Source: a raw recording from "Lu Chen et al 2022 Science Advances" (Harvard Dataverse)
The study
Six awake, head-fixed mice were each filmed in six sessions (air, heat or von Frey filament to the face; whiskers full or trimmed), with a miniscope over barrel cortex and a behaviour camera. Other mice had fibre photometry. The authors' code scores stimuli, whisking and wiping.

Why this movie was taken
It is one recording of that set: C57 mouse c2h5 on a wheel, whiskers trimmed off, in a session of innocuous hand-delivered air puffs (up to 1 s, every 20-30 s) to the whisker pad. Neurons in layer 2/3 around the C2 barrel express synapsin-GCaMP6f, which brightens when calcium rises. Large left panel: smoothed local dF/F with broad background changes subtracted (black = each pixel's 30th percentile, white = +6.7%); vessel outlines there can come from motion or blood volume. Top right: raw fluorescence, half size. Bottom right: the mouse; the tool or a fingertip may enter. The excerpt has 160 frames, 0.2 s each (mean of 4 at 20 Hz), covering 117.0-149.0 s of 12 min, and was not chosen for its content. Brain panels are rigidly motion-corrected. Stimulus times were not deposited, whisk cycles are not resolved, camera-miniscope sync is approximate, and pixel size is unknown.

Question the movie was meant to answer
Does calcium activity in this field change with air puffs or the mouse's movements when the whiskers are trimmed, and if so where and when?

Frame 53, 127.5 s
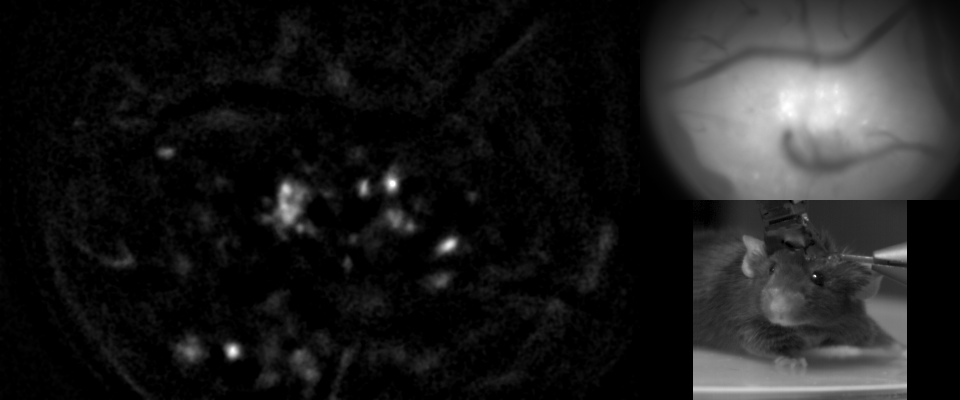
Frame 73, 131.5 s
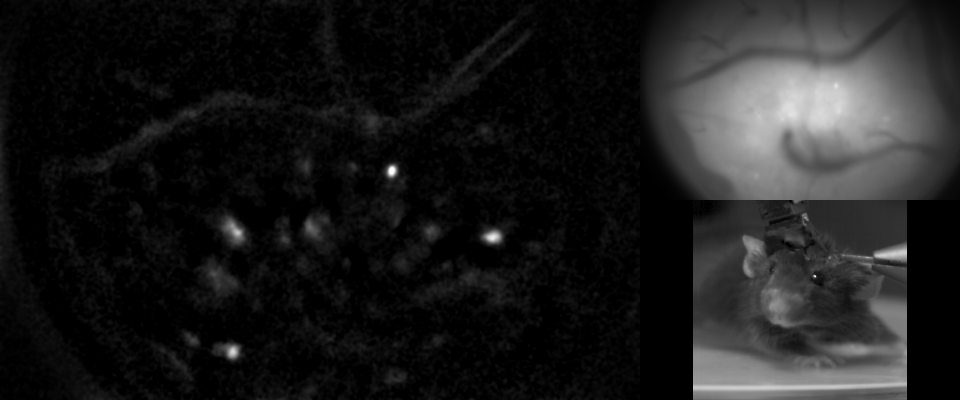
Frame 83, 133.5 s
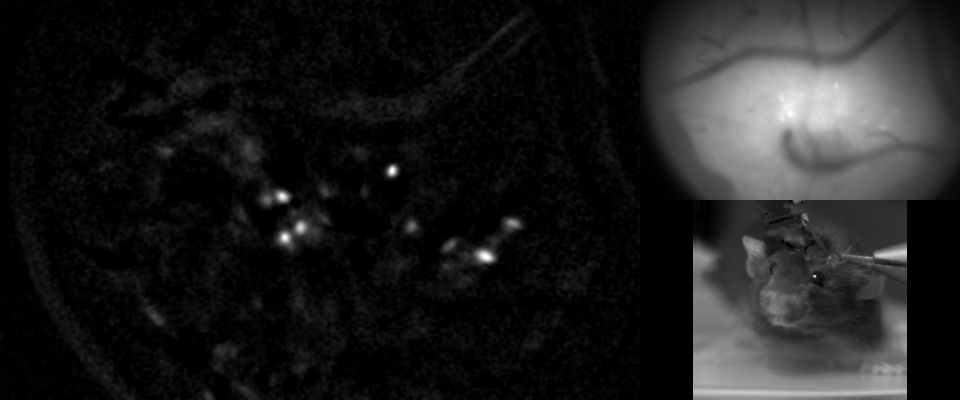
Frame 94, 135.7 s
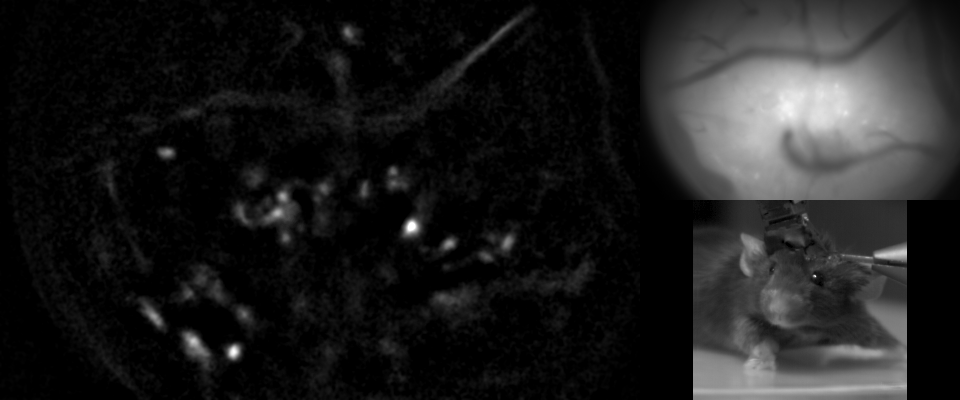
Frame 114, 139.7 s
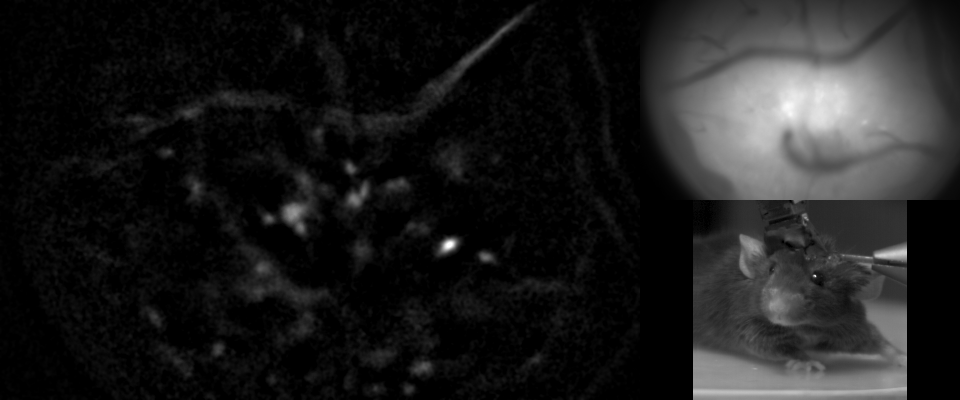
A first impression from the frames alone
A neighbouring pair takes turns repeatedly, not only in the single swap at 137.7-140.1 s. The same two positions seem to trade dominance through much of the excerpt. One leads at 126.9-127.5 s, the other at 133.5-135.1 s and 137.9 s, the first at 138.9-139.7 s, the second from 140.1 to about 143 s, and the first again at 144.4 and 149.0 s. At most handovers the partner is faint. The order persists through rest, stepping and a facial reaction. Mutual suppression through shared interneurons, or slow local competition, could do this. However, local background subtraction can dim a bright cell's neighbour, and independent sparse firing gives some alternation by chance.

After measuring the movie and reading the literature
Two nearby neurons' apparent turn-taking fits chance
Two neighbouring neurons in a mouse's whisker cortex sometimes swap which is brighter, but in this 32-second excerpt they do so no more reliably than two unlinked cells would; weak suppression between them was not testable.

Neurons in layer 2/3 of barrel cortex fire sparsely, and a calcium indicator stretches each burst into a glow of a second or two. Two unlinked cells will often be seen lit one after the other. The question is whether this pair does more than that.

First, what could not be tested: the full 12 minutes, cell types and connections. Partial suppression was poorly testable, since simulated suppression at half or four-fifths strength was found in only 26% and 48% of runs.

What is seen is one pair in one excerpt. Two compact spots about 38 pixels apart brighten and fade separately, and most leaders named by the first reader are right. The claim that the partner is faint at handovers is not: at 139.9 s both are bright, near 132 s both rise together, and the partner's level at onsets is no lower than in shifted traces.

In the raw panel, after fitting neighbouring cells and background, the pair's correlation is +0.02. Lagged correlations as large occur in more than half of other pairs. Simulated strict alternation gave about -0.31 and never reached +0.02, so strict turn-taking is unlikely.

Several measurements lean the other way. One count of leader changes gave P about 0.01, and the lowest of four onset thresholds gave P = 0.024; neither survived a change of scaling or threshold. In demixed traces the cells overlap slightly less than chance at three of four thresholds, with P from 0.25 to 0.33. Significant negative correlations are commoner than 5% among pairs generally, 23 of 128 here, but this pair is not one of them and distant pairs show them too. Excess switching occurs in 10 of 128 matched pairs here and 64 of 1,021 in five other movies, near chance.

B brightens with the mouse's movement (r = 0.44, 0 of 140 shifts as high), A does not. Different drive may therefore contribute, but this is one excerpt with two reactions.

Processing could shape the impression. Local subtraction and the display floor hide dim partners, though lead changes persist in raw fluorescence. Averaging to 0.2 s hides fast interactions, and a 32-second excerpt gives few events, so a chance sequence is easy to pick out.

Work in this layer already reports that neighbours differ greatly in what drives them (PMC1914403). The source paper was not read. The best account, independent sparse activity in a pair chosen by eye, is inferred.

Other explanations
1. Different behavioural drive, which can accompany the main account. For: smoothed B correlates 0.44 with camera motion (0 of 140 circular shifts as high); A -0.04 (P 0.58). Against or limiting: B also rises at about 137 and 139.7 s when motion is low; one excerpt, two reaction episodes, approximate sync. The difference between A and B was not tested.

2. Mutual suppression through shared interneurons (about 5%). For: lead changes at 133-144 s, and non-significant low overlap at three thresholds. Against: correlation not negative, partner not low at onset. A's decay is 0.62 and 1.05 s with B rising or on, 0.36-1.10 s in other fits, uninformative because fits are short and B was partly active in one of the comparison stretches.

3. Local subtraction dims the neighbour (about 3% as main cause). For: known risk, display floor at zero. Against: lead changes persist in raw/annulus and demixed raw traces.

4. Vessel, motion or a mixed source (about 3%). Against: compact, fast rise, slow fade. For: at about 122 s A's site is mixed with an adjacent source at (458,231); demixed r 0.59 with it.

The remaining few per cent is unassigned.

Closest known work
Nearest opened: PMC1914403 (passages), two-photon calcium imaging in mouse barrel cortex layer 2/3. Same: neighbouring cells, even within 50 micrometres, can have very different whisker selectivity, so unlike activity in neighbours is ordinary. Differs: bulk-loaded dye and whisker deflection; it reports high positive trial-to-trial correlation, not spontaneous alternation. Nothing is left as new here, since no alternation beyond chance was shown.

PMC7616379 (abstract in search only): sparse layer 2/3 coding and sensory-evoked inhibition; a lead for suppression, task-based and optogenetic.

PMC7384547 (passages): background modelling in one-photon data; method only.

PMC9243138: only a reference-list passage returned; no comparison possible.

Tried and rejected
- Local subtraction as the cause: lead changes persist in raw/annulus and demixed traces.
- Repeated frames: none; saturation 0.02% of local-panel pixels.
- Max-normalised switch excess (P about 0.01): unstable to scaling and threshold.
- Low-threshold onset alternation (P 0.024): lost at three higher thresholds.
- B following A by about 1.5 s: common among other pairs.
- My earlier statement that overlap is above chance: withdrawn. It holds for the floored local panel, not for demixed traces above 20%.
- My earlier use of decay times as evidence of no silencing: withdrawn as uninformative.
- General anticorrelation: significant negative r (P<=0.05) occurs in 23 of 128 pairs in the main movie and 222 of 1,021 in the others, more than the nominal 5%. It is not special to neighbours: fractions with r below -0.2 are similar at 30-46 px and 150-300 px (0.25 and 0.27 in the main movie), though in four of the other five movies the nearer fraction is slightly to moderately higher. Annulus division and slow shared trends can produce it; not resolved. A-B itself is not among them.

